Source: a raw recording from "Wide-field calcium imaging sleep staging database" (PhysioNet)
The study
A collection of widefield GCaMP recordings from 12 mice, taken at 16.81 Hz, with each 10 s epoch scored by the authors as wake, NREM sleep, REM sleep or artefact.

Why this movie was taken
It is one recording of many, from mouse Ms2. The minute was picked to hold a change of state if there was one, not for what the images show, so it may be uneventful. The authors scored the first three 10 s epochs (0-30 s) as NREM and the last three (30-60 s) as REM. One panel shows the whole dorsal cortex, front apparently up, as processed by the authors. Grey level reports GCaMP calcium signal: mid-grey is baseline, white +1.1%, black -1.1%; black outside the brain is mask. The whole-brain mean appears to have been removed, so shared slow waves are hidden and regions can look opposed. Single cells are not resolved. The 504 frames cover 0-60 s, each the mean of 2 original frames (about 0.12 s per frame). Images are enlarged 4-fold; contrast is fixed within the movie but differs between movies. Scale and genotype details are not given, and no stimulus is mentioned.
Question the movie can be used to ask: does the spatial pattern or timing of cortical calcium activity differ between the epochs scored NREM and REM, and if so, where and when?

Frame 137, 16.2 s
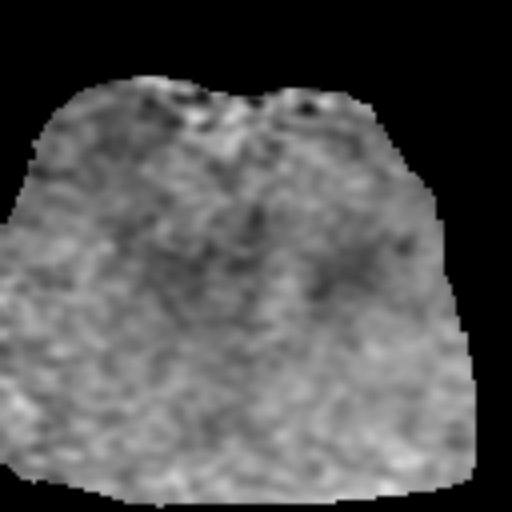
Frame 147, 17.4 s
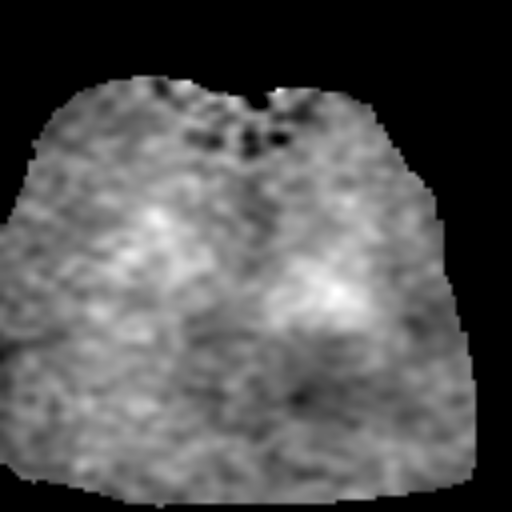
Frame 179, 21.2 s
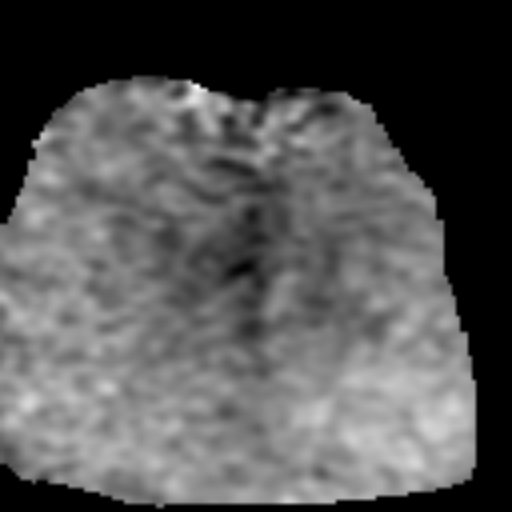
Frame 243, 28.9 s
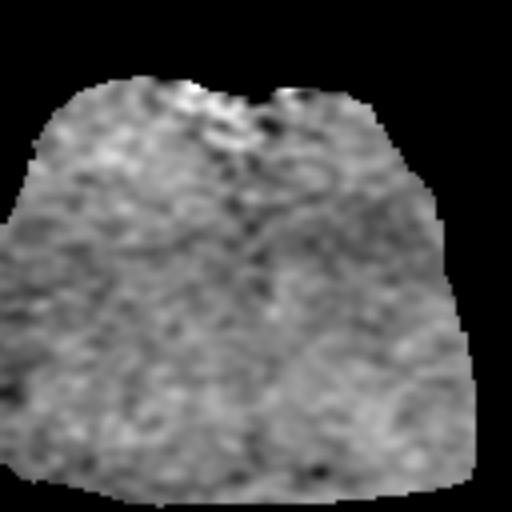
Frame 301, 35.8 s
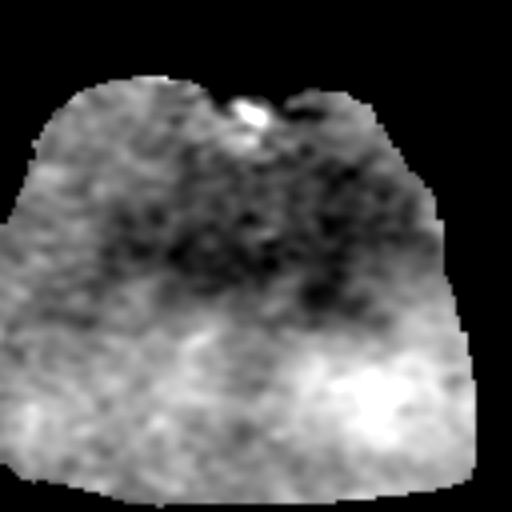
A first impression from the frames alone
Sensorimotor-posterior balance flips about 9 s before the scored REM onset, followed by a low-contrast gap. Seen in frames: sustained sensorimotor bursts stop at about 21 s and the opposite arrangement appears in episodes (21.2, 27.3 s). Regional contrast is then weak around 29-31 s before the strong REM-scored lows. Established: rodents often show a brief intermediate state between NREM and REM, and the notes cite an occipital-high pattern that becomes commoner before REM. Inference: cortex may leave NREM in at least two steps, with bursting ending first and stable sensorimotor lows coming later, and 10 s scoring would blur this. A wake-scored minute from this mouse reversed sign without REM, so drift or an ordinary NREM pattern remains possible.

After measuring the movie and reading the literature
Early cortical flip before REM is not REM-specific
In one of three recorded switches from non-dream to dream sleep, the balance between sensorimotor and back cortex reversed about nine seconds before the scored change, but an equally long reversal also occurred in non-dream sleep that was not followed by dream sleep within that minute.

A lasting reversal about 9 s before scored REM is seen in 1 of 3 NREM-to-REM movies. The test that would have made it special, its absence from NREM not leading to REM, came out against it. The test of whether REM had already begun needs EEG and EMG, which are not available.

What is seen. In the first 21 s medial sensorimotor cortex is brighter than posterior cortex on both sides. The balance then reverses, from +0.33 before 21.2 s to -0.31 at 21.2-30 s, and does not return when smoothed. The best step is 21.2 s (bootstrap 20.7-22.0 s), unchanged in 9 of 9 region placements and without the movement-marked frames. Whole-cortex components break at the same time. Yet a ramp explains 63% of the balance against 65% for the step, and the bursts had weakened from 15 s before a final one.

The later stages are weaker. Contrast at 29-31 s is low but equalled at 14-16 s. Frontal cortex brightens at about 28 s and focal sensorimotor lows deepen from 35 s, but the regional balance is already near its early-REM level before 29 s.

A brief streaked disturbance at 19.9-20.2 s, probably movement, precedes the flip. None of 5 large changes tested in three other movies had one, so a twitch is not a general requirement.

Other movies argue against a fixed sequence. Ms2_fc9 is posterior-high throughout the 30 s before REM and steps at 31 s; Ms6 swings, then steps at 33 s. Ms2_fc1, in NREM with no REM during the following 47 s, holds the reversed balance for at least 13 s with no burst frames. Ms2_fc8, mostly wake, drifts the same way for 26.6 s.

The likeliest account is the published one: NREM alternates between a REM-like, posterior-high pattern and its opposite, with the former commoner before REM (Wang et al., PMC9653484). By their cut-offs REM-like frames rise here from 1-5% to 56% at 20-30 s. Against this, my REM map is not specific to REM: it correlates 0.72 with NREM in its own movie and matches 73% of wake-scored frames at 30-40 s in Ms2_fc8, unlike their wake result. The long single flip is also less like an oscillation.

Removal of the brain mean forces regions to oppose, and vascular signals may remain: the balance tracks the midline sinus inversely here (-0.67) but not consistently elsewhere. Frame averaging cannot create the flip; the one-minute excerpt hides any slower cycle. No paper came with the record. The mechanism is untested, and nothing is claimed beyond these movies from two mice in transition.

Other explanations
1. Slow drift, haemodynamic residue or the effect of mean removal. About 12%. For: a ramp fits nearly as well (63% vs 65%); D anticorrelates with the midline-sinus signal here (-0.67); Ms2_fc8, mostly wake, slides through zero at 22-29 s and stays low for 26.6 s; mean removal forces opposition; arterioles dilate further from NREM to REM (PMC7758068). Against: D goes from 0.42 to -0.22 within about 2 s; sinus correlation is inconsistent in the other five movies (-0.36, +0.13, -0.22, +0.13, -0.95).

2. REM or a transitional period already under way at ~21 s, hidden by 10 s epochs. About 10%. For: coarse labels; mouse scorers agree only moderately on this boundary, mean marked duration 3.6 s (PMC13474266). Against, weakly: 0.5-3.5 Hz fluctuation of D does not fall steadily at 21 s (0.174, 0.138, 0.154, 0.176 over 20-40 s; earlier 0.139-0.163 at 5-20 s). But this stand-in is poor: in Ms6 it falls clearly only well into REM, and in Ms2_fc9 hardly at all.

3. A twitch or brief arousal at ~20 s ended the sensorimotor-high pattern. About 7%. For: disturbance at 19.9-20.2 s during the last burst; Wang et al. see more REM-opponent events in microarousals. Against: 0 of 5 large pattern changes tested in three other movies had a disturbance above 5 SD in the preceding 2.5 s (maximum 3.3); removing the frames does not move the step; no EMG.

4. A genuine ordered two-step exit from NREM. About 6%. For: step at 21.2 s, frontal rise at ~28 s, deeper focal lows from ~35 s. Against: 1 of 3 transitions. Ms2_fc9 has the REM-like sign for all the preceding 30 s and steps at 31.1 s; Ms6 swings and steps at 32.9-33.0 s. No break at 29-31 s among the first five here. The same long reversal occurs without REM.

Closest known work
PMC9653484 (Wang et al. 2022; opened) is the nearest. Same: mouse widefield calcium with global signal removed; REM is occipital-high and sensorimotor-low; NREM alternates between this and its opposite; REM-like frames increase linearly over the 20 s before REM. Differs: averages of 15 recordings from 5 mice with 5 s EEG/EMG scoring; I found no single-transition change point or low-contrast gap in the passages read. Fig. 6a plots individual recordings by its caption and might show abrupt flips; not viewable. Left as new: only the abruptness and order of events in one transition, which this dataset's other movies do not repeat.

PMC13474266 (opened in part): NREM-REM boundaries in mice are extended and scorer-dependent (agreement 0.617, 3.57 s). EEG/EMG only, no cortical map.

PMC13270127 (opened in part): activity changes before NREM-REM transitions, but in brainstem Neuropixels recordings.

PMC7758068 (opened in part): vascular change across NREM to REM; relevant to contamination.

PMC7567828 (not opened; opening seen): spindles and REM onset, LFP and units.

PMC13357931 (not opened; opening seen): finer mouse NREM substages from deep electrodes.

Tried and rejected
- Repeated frames: none; consecutive frames all differ, odd and even steps equal, so 'about 252 distinct' is not supported.
- Saturation: at most 0.62% of pixels at the black limit in any 10 s of this movie.
- Averaging and excerpting: pairs of frames averaged to 0.12 s cannot make a flip lasting 39 s, but a 60 s excerpt cannot show whether it is part of a slower cycle, and runs at its edges are clipped.
- Mean removal cannot be undone here: which region truly changed is unknown.
- Gap as a unique event: rejected.
- Second step in D near 30-35 s: not found, 50.8 s instead; whole-cortex breaks at 51.5, 39.6, 5.4, 34.9 s.
- Region placement: step unchanged in 9 of 9.
- Movement frames removed: step unchanged.
- Fast-band amplitude as EEG stand-in, front-edge motion measure, sinus control: indecisive.
- Regions in Ms6 and Ms1 were drawn for different fields of view and match only approximately. No drift or focus correction was possible on processed data.

